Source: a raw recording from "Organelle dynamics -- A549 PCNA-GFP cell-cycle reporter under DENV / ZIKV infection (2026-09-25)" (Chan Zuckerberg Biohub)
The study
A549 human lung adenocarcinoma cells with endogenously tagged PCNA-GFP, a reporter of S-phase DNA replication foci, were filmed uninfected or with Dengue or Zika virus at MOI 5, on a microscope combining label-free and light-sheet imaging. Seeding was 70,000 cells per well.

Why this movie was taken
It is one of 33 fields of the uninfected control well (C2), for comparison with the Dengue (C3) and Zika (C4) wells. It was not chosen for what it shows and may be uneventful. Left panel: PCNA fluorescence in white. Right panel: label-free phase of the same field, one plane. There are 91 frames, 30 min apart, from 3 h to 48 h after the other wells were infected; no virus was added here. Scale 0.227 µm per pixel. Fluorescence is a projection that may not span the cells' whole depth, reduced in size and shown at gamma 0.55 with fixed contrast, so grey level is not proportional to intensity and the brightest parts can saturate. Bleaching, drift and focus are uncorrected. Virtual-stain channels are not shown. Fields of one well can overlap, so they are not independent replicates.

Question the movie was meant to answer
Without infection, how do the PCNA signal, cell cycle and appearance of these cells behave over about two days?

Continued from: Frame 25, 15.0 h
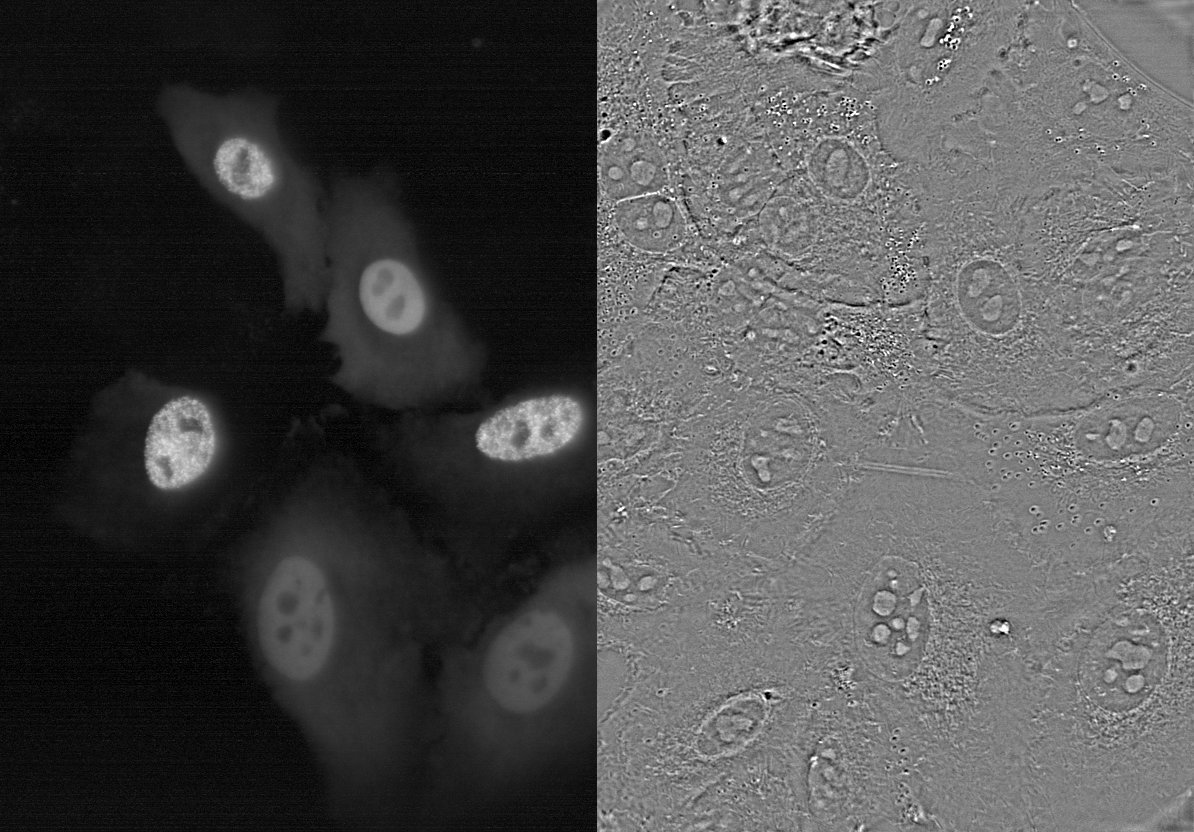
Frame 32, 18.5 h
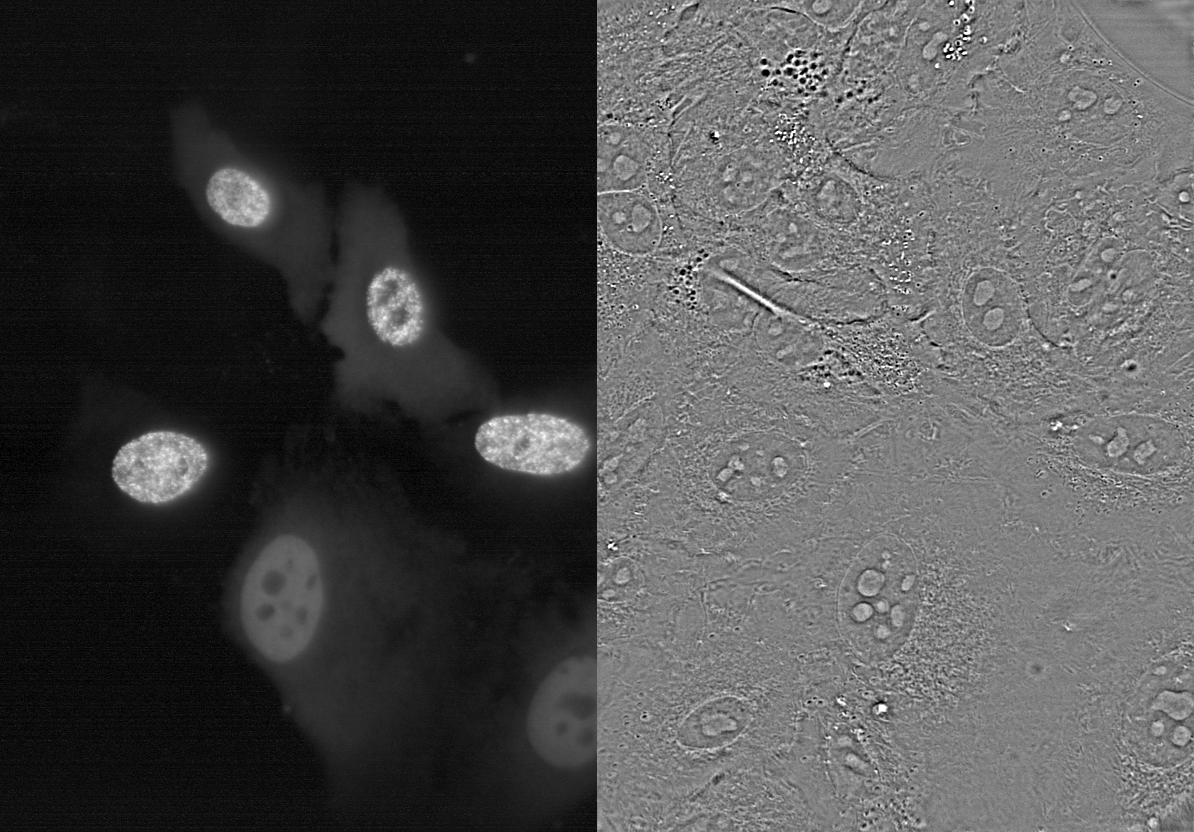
The second small-nucleus cell enters S phase: its PCNA is smooth at 17.0 h, and by 17.5 h it has condensed into bright foci on a darkened nucleoplasm, still present at 18.5 h. Its earlier diffuse state was therefore G1, at least 14 h of it. It follows its possible sister by about four hours, yet the switch itself fits within one frame interval, as expected if commitment varies between cells but origin firing, once licensed origins are activated by CDK and DDK, is abrupt.

In that possible sister, foci blend into a finer pattern. The two cells that began replicating earliest show scattered brighter clumps, and their nucleolar voids partly fill in although phase still shows nucleoli. Replication may be moving toward nuclear-edge and perinucleolar chromatin in mid S, but overlap in projection could contribute.

The very large cell's daughters stay in apparent G1 and separate again as the right one moves away. At the upper border, two granular bodies replace the sphere by 15.5 h, and from 16.0 h a sharp boundary separates them, so the rounded cell most likely divided. The right one flattens first; the left stays thick until about 17.5 h, then spreads at 18.0 h and reveals a cluster of large dark droplets.

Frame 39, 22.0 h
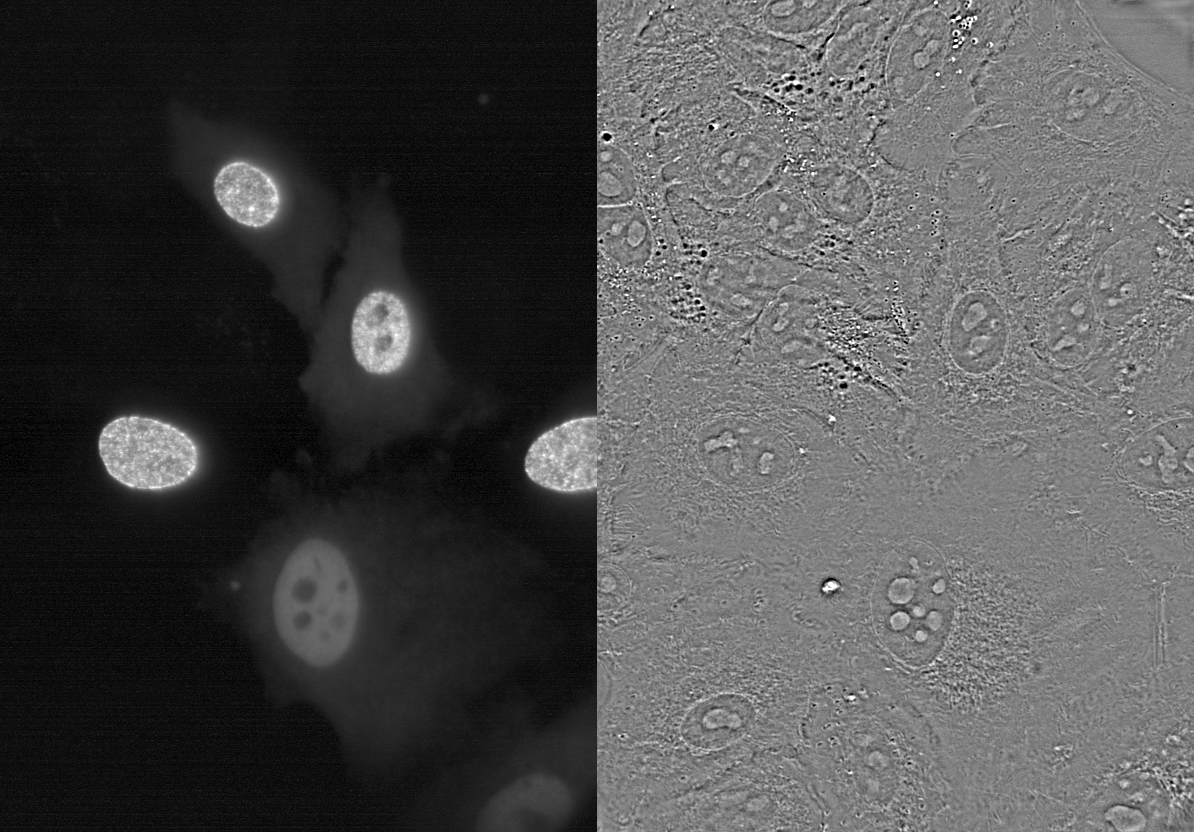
The two cells that began replicating earliest now appear to be in mid S. By 21.0 to 22.0 h their PCNA traces the nuclear rim as well as filling the interior with fine foci, most clearly in the left nucleus. This supports the suggested shift toward nuclear-edge chromatin, where later-replicating, lamina-associated DNA is known to lie. Neither shows the large, sparse late-S foci, about 11 h after onset. The upper-left cell gains a similar rim with a few brighter spots by 22.0 h, some 8.5 h into S. In its possible sister, the coarse foci blend into a finer pattern around well-defined nucleolar voids, repeating the earlier cells' sequence.

The very large cell's daughters keep diffuse PCNA, so apparent G1 has lasted about 13 h after division; the right one migrates partly out of view. The compact refractile body travels along the left daughter's margin rather than staying between them, compatible with a midbody remnant carried by one daughter or with adherent debris.

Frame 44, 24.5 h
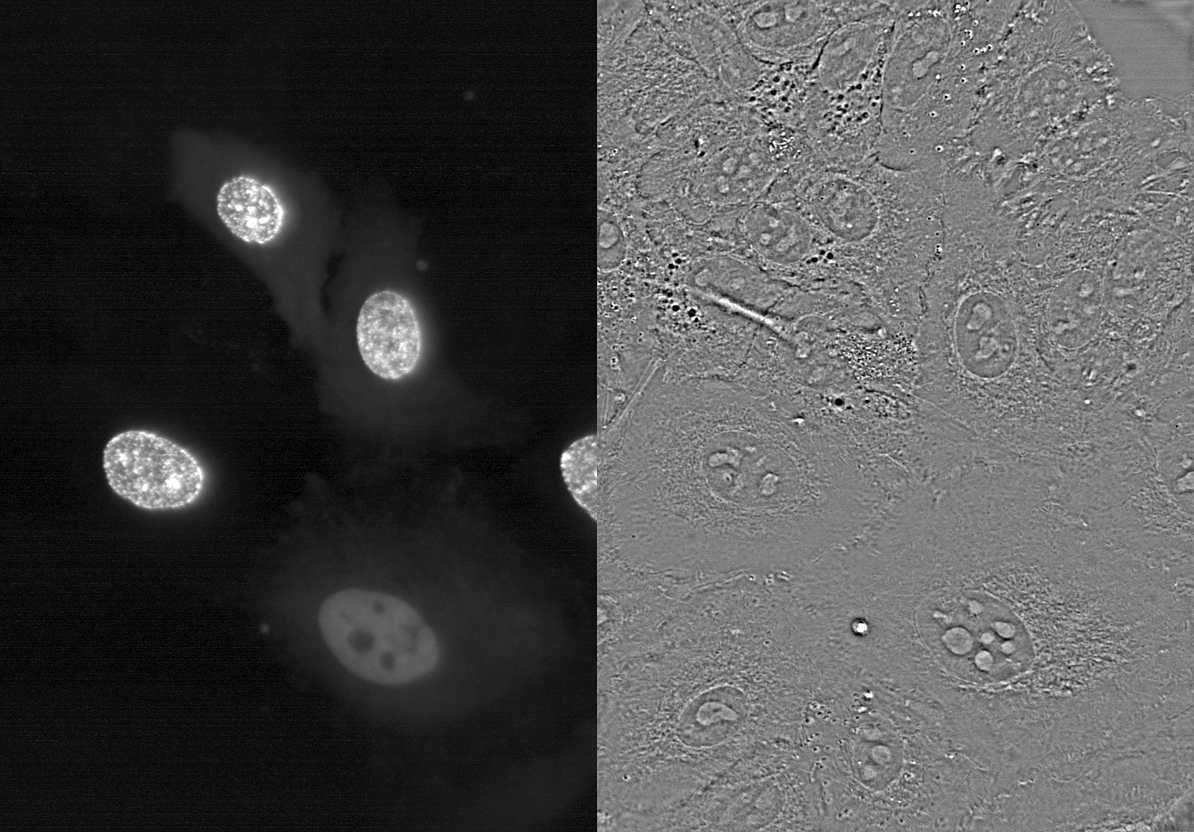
Replication is moving into a later pattern. In the left nucleus and the upper-left cell, PCNA gathers into large bright clumps, some beside nucleoli, that are clear from 24.0 h and stronger by 24.5 h. The nuclear rim stays beaded. Neighbouring forks are probably firing together in heterochromatin, consistent with mid-to-late S about 13 h and 11 h after onset, though many small foci persist. The central cell is still focal as its nucleus slides out of the field, so the end of its S phase will not be seen unless it returns. The second small-nucleus cell follows the others: its nucleolar voids progressively fill with foci and its rim sharpens, about 7 h into S.

The very large cell's daughters diverge. The right one enters S phase about 13.5 h after division: its PCNA is smooth at 22.0 h and broken into distinct foci at 22.5 h, and the foci are still visible at 23.0 h and at the edge at 23.5 h as the nucleus leaves view. The left stays diffuse while its nucleus rotates, so its apparent G1 now exceeds 15 h.

At the upper right, an unlabelled cell is rounded with retraction fibres at 23.5 h; two nuclei lie in its respread area by 24.5 h, consistent with completed mitosis.

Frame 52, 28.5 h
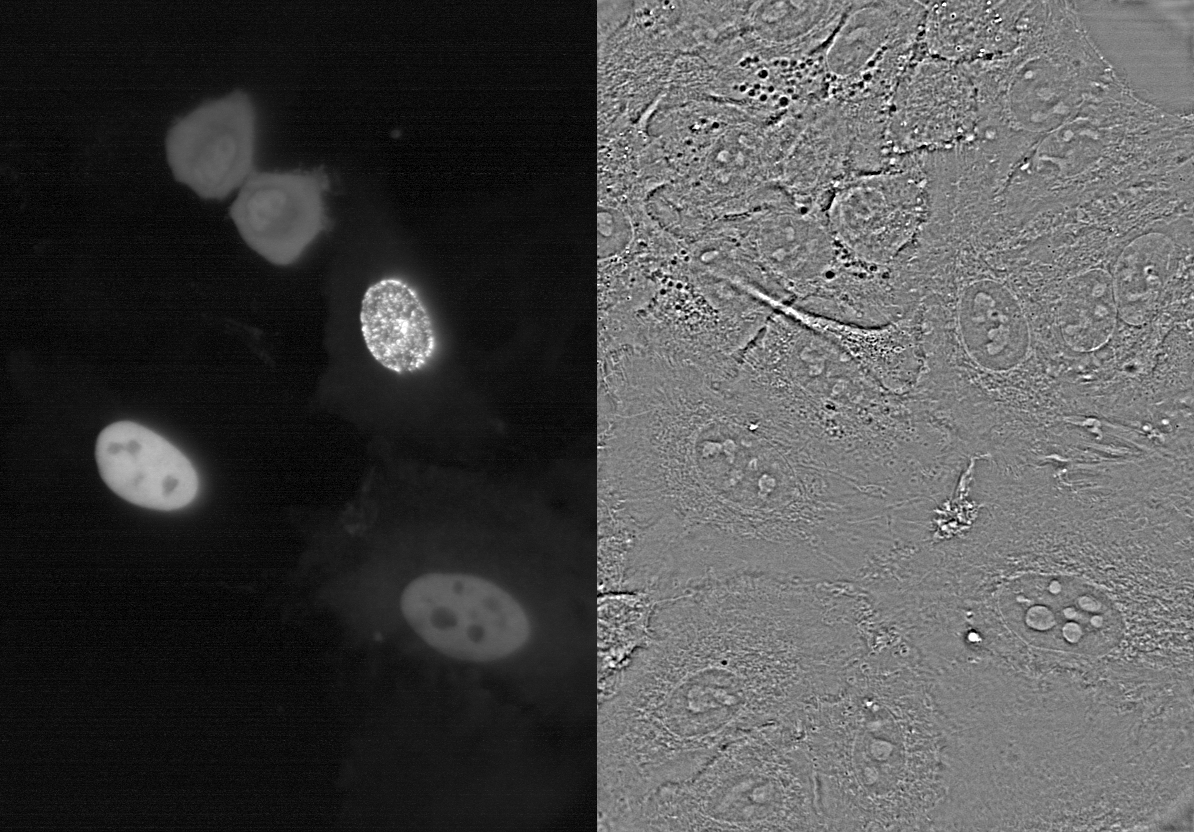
Two cells finish S phase, and one goes on to divide, giving the first S-to-mitosis sequence the reporter follows here. The upper-left cell passes through large, sparse late-S clumps at 25.5 h, and by 26.0 h its PCNA is diffuse with only a few specks, probably because clamps are being unloaded as the last forks terminate. S phase thus lasted about 12 h. G2 was short, about an hour: the nucleus is intact at 26.5 h, and by 27.0 h its envelope has opened and PCNA fills the contracted cell. At 27.5 h the cell is constricted with a PCNA-poor zone in each half, probably the separated chromosomes, and by 28.0 h there are two daughters. At 28.5 h they spread, with faint nuclear outlines returning.

The left nucleus passes through large, sparse late-S foci at 26.0 h and is almost uniform by 26.5 h, ending roughly 15 h of S. It stays diffuse around its nucleoli, now in G2 for about two hours. The second small-nucleus cell gains brighter clumps and a beaded rim, about 11 h into S.

The remaining daughter of the very large cell stays diffuse over 19 h after division, in prolonged G1 or possibly quiescence. An unlabelled upper cell rounds up at 28.0 h, and two respreading cells, probably its daughters, follow.

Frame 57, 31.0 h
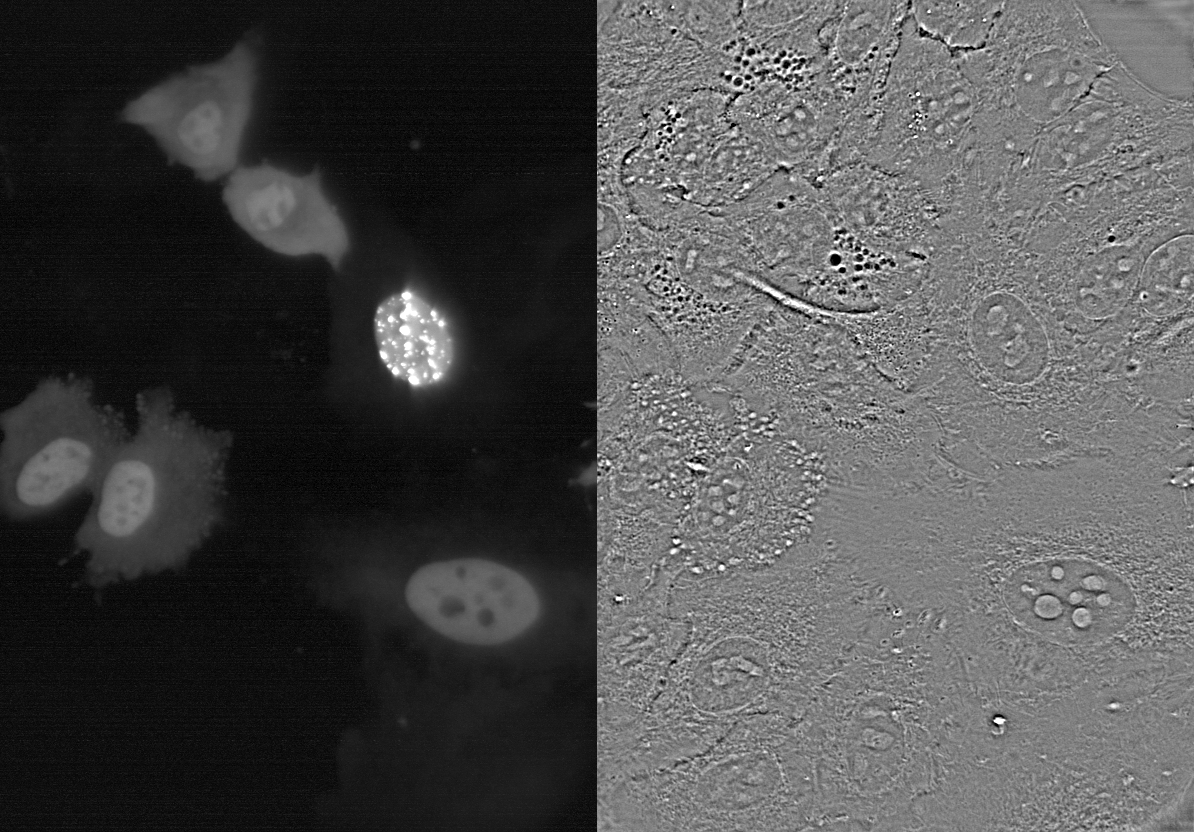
The left cell completes the second S-to-mitosis sequence. Its PCNA is diffuse around intact nucleoli until 29.0 h; by 29.5 h it is a rounded body with PCNA throughout and retraction fibres, and by 30.0 h two blebbing daughters. G2 thus lasted about 2.5 to 3 h, longer than in the upper-left cell. By 30.5 h both daughters already have bright nuclei, and by 31.0 h several small nucleolar voids, as expected when nucleoli reform at multiple rDNA sites.

Nuclear recovery is much slower in the upper-left cell's daughters: three hours after division their nuclei are irregular and only modestly brighter than the cytoplasm. Import or envelope reassembly may differ, though thickness confounds the comparison.

The second small-nucleus cell reaches late S about 13.5 h after onset. Its foci coarsen into large, sparser clumps while the signal between them rises at 31.0 h, probably as clamps unload from finished domains.

An unlabelled upper cell rounds up and divides within an hour. The very large cell's daughter stays diffuse, about 22 h after division.

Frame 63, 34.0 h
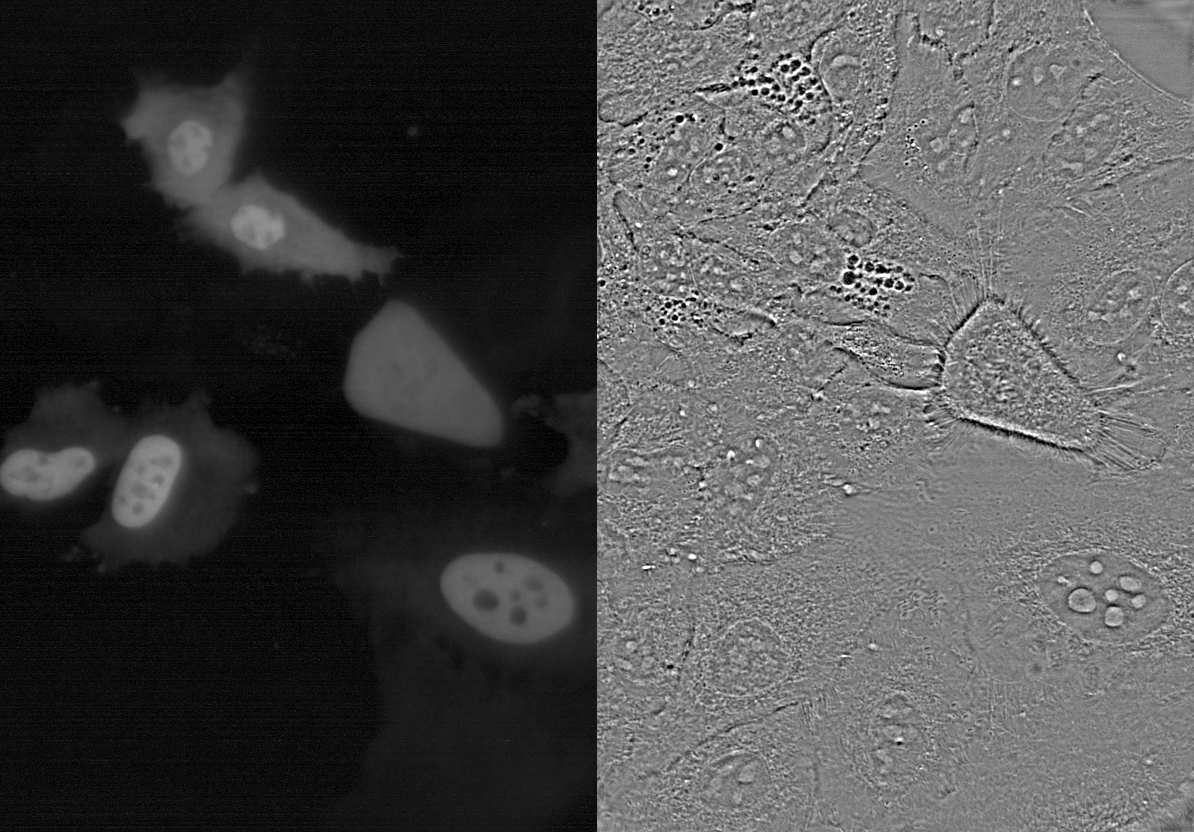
The second small-nucleus cell gives the third S-to-mitosis sequence. Its late-S clumps, still bright at 31.0 h, are reduced to a few specks by 31.5 h and gone by 32.0 h. Many clamps were probably unloaded together as the last heterochromatic forks terminated. S phase thus took about 14 h, and G2, with PCNA diffuse around intact nucleoli, about 2 to 2.5 h. By 34.0 h the envelope has opened and PCNA fills the whole cell, which is still angular and pulling in on dense retraction fibres, so mitosis is probably early.

Two adjacent unlabelled cells divide half an hour apart, at 32.0 and 32.5 h, and respread quickly. While rounded they show a very faint glow, again suggesting trace reporter or autofluorescence.

The upper-left cell's daughters gain only modest nuclear contrast six hours after division, and one nucleus is lobed. The left cell's daughters have brighter, focus-free nuclei, as expected in G1. The very large cell's daughter stays diffuse, about 25 h after division.

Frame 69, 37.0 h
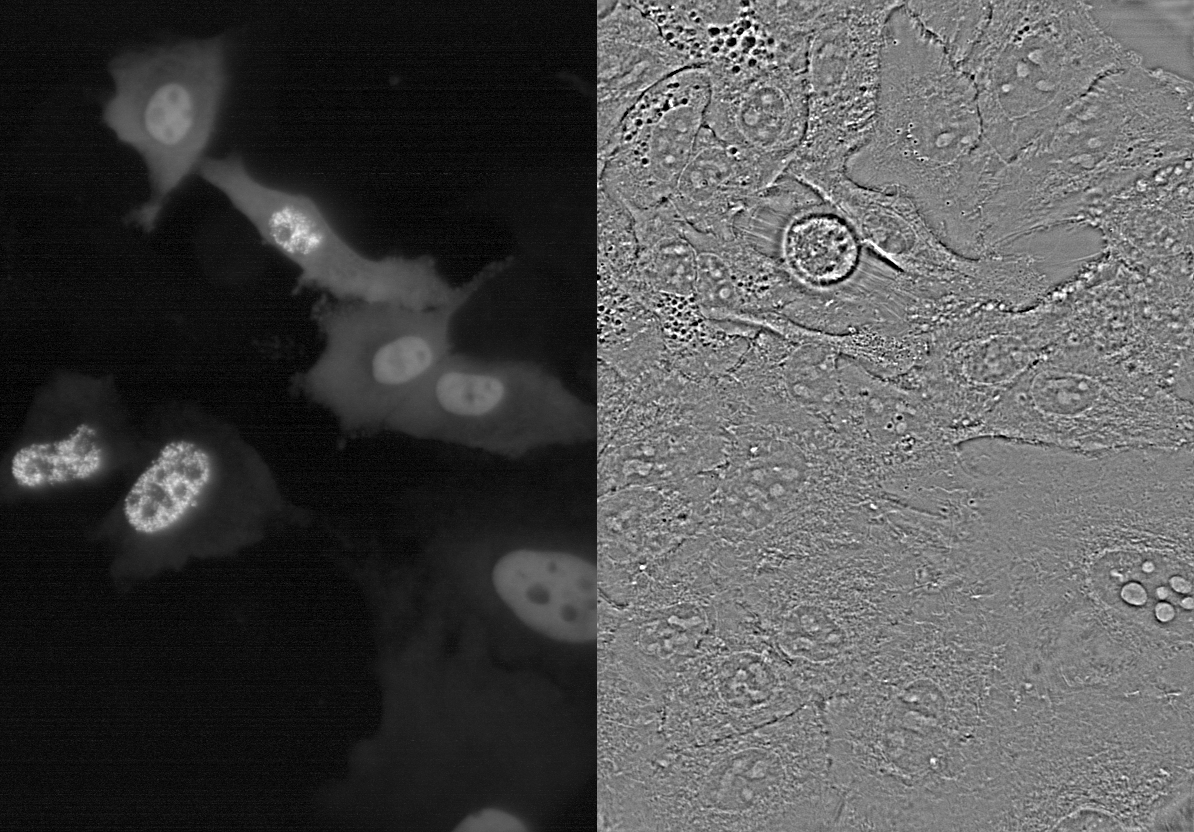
Three newborn cells begin replicating, so the reporter now follows G1 from division to S-phase entry. The left cell's daughters keep PCNA diffuse through 35.5 h, then both show foci at 36.0 h, which brighten as the nucleoplasm darkens. Their G1 lasted about 6 h, and their synchrony suggests they inherited similar CDK activity or licensing state. The lower of the upper-left cell's daughters follows at 36.5 h, after roughly 8.5 h of G1, while its sister remains diffuse. Its persistent cytoplasmic PCNA shows that modest nuclear enrichment did not prevent clamp loading.

The second small-nucleus cell divides: it is constricting at 34.5 h and is two daughters by 35.0 h, with faint nuclei that gain contrast by 37.0 h without foci, as expected in early G1.

An unlabelled lower cell rounds and divides within an hour. Another, probably the droplet-laden cell, is spherical at 37.0 h, perhaps in mitosis. The very large cell's daughter stays diffuse about 28 h after division, making quiescence or arrest more plausible.

